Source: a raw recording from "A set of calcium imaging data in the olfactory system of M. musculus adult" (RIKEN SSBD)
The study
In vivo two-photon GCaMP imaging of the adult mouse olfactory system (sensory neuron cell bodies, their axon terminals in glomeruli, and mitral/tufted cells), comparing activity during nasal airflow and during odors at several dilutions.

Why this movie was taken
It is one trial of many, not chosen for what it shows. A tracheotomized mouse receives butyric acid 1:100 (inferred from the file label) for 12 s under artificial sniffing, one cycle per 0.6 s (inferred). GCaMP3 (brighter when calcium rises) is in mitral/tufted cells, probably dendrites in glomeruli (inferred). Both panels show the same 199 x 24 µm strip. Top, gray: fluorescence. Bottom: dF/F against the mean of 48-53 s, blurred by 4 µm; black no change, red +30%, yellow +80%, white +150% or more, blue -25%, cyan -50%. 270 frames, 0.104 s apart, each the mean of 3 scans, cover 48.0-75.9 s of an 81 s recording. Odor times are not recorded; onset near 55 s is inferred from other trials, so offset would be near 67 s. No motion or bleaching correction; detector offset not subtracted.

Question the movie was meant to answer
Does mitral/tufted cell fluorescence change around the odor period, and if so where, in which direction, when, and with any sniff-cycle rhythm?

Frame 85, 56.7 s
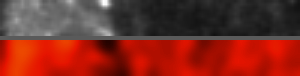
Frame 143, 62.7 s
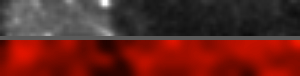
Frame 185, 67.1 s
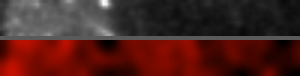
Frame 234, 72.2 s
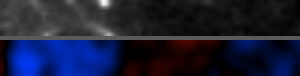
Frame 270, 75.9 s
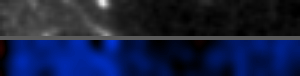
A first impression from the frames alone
After the odor the tufts lose their sniff swing together with their mean calcium, then regain both. Seen: the last full pulse peaks at 67.3 s and the next is missing. The tufts fall to about 15-20% below baseline by 68-69 s, and their 0.60 s swing drops from about 8% before odor to about 1% at 69-72 s. From about 73 s the swing returns to 3-4% as the mean rises. Dim tissue keeps swinging by about 5%, so lost airflow delivery, shared movement or a brightness change does not explain the loss. Inference: the glomerulus passes through a post-odor state in which airflow input is not relayed, through sensory adaptation, presynaptic GABA-B inhibition or postsynaptic inhibition. Airflow-evoked transmission could then serve as a probe of recovery after odor.

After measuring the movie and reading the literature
One glomerulus nearly stops following airflow after odor
In 4 of 4 trials of one odor at one site, after 12 seconds of strong butyric acid smell a bright spot in the mouse olfactory bulb almost stopped following each artificial sniff for about four seconds and dropped below its resting brightness, while neighbouring tissue kept pulsing, and then it began to follow the sniffs again.

The cause is untested: no sensory-terminal, drug, red-label, blank or other-dilution movie was available. What follows concerns one glomerulus, one odor, four trials.

Air is drawn through the nose every 0.6 s, and mitral/tufted tufts brighten with each artificial sniff even before odor. After butyric acid the bright tufts almost stop doing so although air still arrives. In the main movie, with display gamma undone, the tuft swing (half-amplitude) is 13.4% of baseline before odor, 26.7% in odor, 0.5% at 68.5-71.5 s and 4.6% at 73-75.9 s. From the last peak at 67.3 s the signal decays with a 0.35 s time constant to a floor about 30% below baseline, then climbs with its swing from about 72 s. In 4 of 4 trials the silent-window swing is 4-7% of its pre-odor size. Adding 5% of the pre-odor waveform back is detected in all four, so the loss is 93-96%, not demonstrably total.

Adjacent dim tissue keeps 91-97% of its swing, so airflow continued. Against strict specificity, far-right dim tissue loses about a third of its swing and later falls below baseline. Movie 26 drifts and loses contrast, but the still trials agree.

Processing is unlikely to have produced this. Three-scan averaging leaves about six samples per sniff and is the same before and after odor. Gamma and the dF/F baseline cannot remove a swing in one region only. The detector offset changes percentages, not the within-tuft ratio of swings. The excerpt ends at 75.9 s, so full recovery is not seen.

A local post-odor state lacking airflow-driven signal is therefore well supported; its mechanism is not. Refractory sensory neurons are favoured because published habituation is peripheral and suppressed calcium usually accompanies reduced glutamate. Inhibition in the bulb remains open, and GCaMP3 may hide small swings at low calcium. Missing sniff pulses explain only about 45-65% of the dip. The returning swing is phase-advanced, but adjacent tissue shares most of that shift, so I no longer use it as evidence.

The record has no paper text and the likely source could not be opened. The nearest paper opened, PMC8059884, links mitral/tufted suppression to reduced glutamate up to 500 ms after odor. What remains new, in the passages read, is the seconds-long near-loss and regrowth of the clean-air sniff response. Imaging sensory terminals of this glomerulus, with and without GABA-B blockade, would decide the site.

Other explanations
1. Bulbar inhibition (GABA-B at sensory terminals, or inhibition or after-hyperpolarization of mitral/tufted cells). For: onset within about one sniff, recovery over seconds. Against: no direct test either way. About 35%; may act together with adaptation.

2. Indicator floor: GCaMP3 may hide small swings when calcium is low. For: the mean sits on a flat floor and the swing grows with the mean (r 0.79-0.96). Not excluded; 30-40% that it exaggerates the loss. Some fall in drive is still needed to reach the floor.

3. Airflow stopped or weakened. Against: adjacent dim tissue keeps 91-97% of its swing. For, weakly: the far-right tissue loses about a third, and a phase shift of 16-26 degrees is shared by all regions late in the trial, so airflow or clock timing may have changed slightly. Under 5% as the cause.

4. Movement. Against: the effect is equal in trials with drift (26, 27) and without (29, 30). Movie 26 shifts by 1.35-2.05 px and its line contrast falls from 19 to 7-10, so that trial alone would not be convincing. Axial drift is not formally excluded. About 3%.

5. Bleaching or brightness change. Against: the mean rises again. Under 2%.

6. Dim swing is scatter from the tuft. Against: it persists when the tuft swing is lost and differs by about 72-79 degrees in phase during odor.

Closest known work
Nearest: PMC8059884 (opened). Glutamate and mitral/tufted calcium in the same glomerulus; suppression below baseline nearly always occurs with reduced glutamate, possibly input adaptation. Same: suppressed calcium linked to reduced drive. Differs: its suppression window runs from odor onset to 500 ms after odor. Left as new here: near-loss and regrowth of the air-driven sniff swing for seconds after odor, in one glomerulus.

PMC4585128 (opened): peripheral habituation after 30 s of odor, recovered by about 6 min. Differs: probed with odor, not airflow; minutes.

PMC13116878 (opened): basal glomerular activity depends partly on airflow-driven input. Differs: no sniff cycles; odor-off map 10-14 min later.

PMC7378796 (opened): sniff-locking of terminals and mitral/tufted cells; no post-odor loss in passages read.

PMC6597857 (opened): artificial inhalation at 0.25 Hz; few clean-air responses; small transients after odor probably reflect residual odor.

PMC4219419 (opened): no tufted off responses, occasional mitral ones.

PMC3610170 (opened): sniff-driven summed fluorescence and habituation.

PMC6768483, PMC7335155, PMC4672005, PMC5719977, PMC3027679 (opened): no matching result in passages read.

Patterson 2013 on odor afterimages could not be opened; memory only.

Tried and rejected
Rejected as main cause: loss of airflow, lateral motion, bleaching, black clipping, scatter from the tuft. Rejected: pure multiplicative gain, since swing over current mean fell from about 0.14 to 0.004-0.019 (main and movies 26, 30). Rejected: the dip as wholly the sum of missing identical pulses, which predicts troughs 0.06-0.09 above the floor against 0.16-0.22 observed. Rejected: complete abolition (4-7% residual); loss strictly confined to the tufts; phase advance in recovery as tuft-specific evidence. Opening FOV1_1 and FOV1_28 was refused.

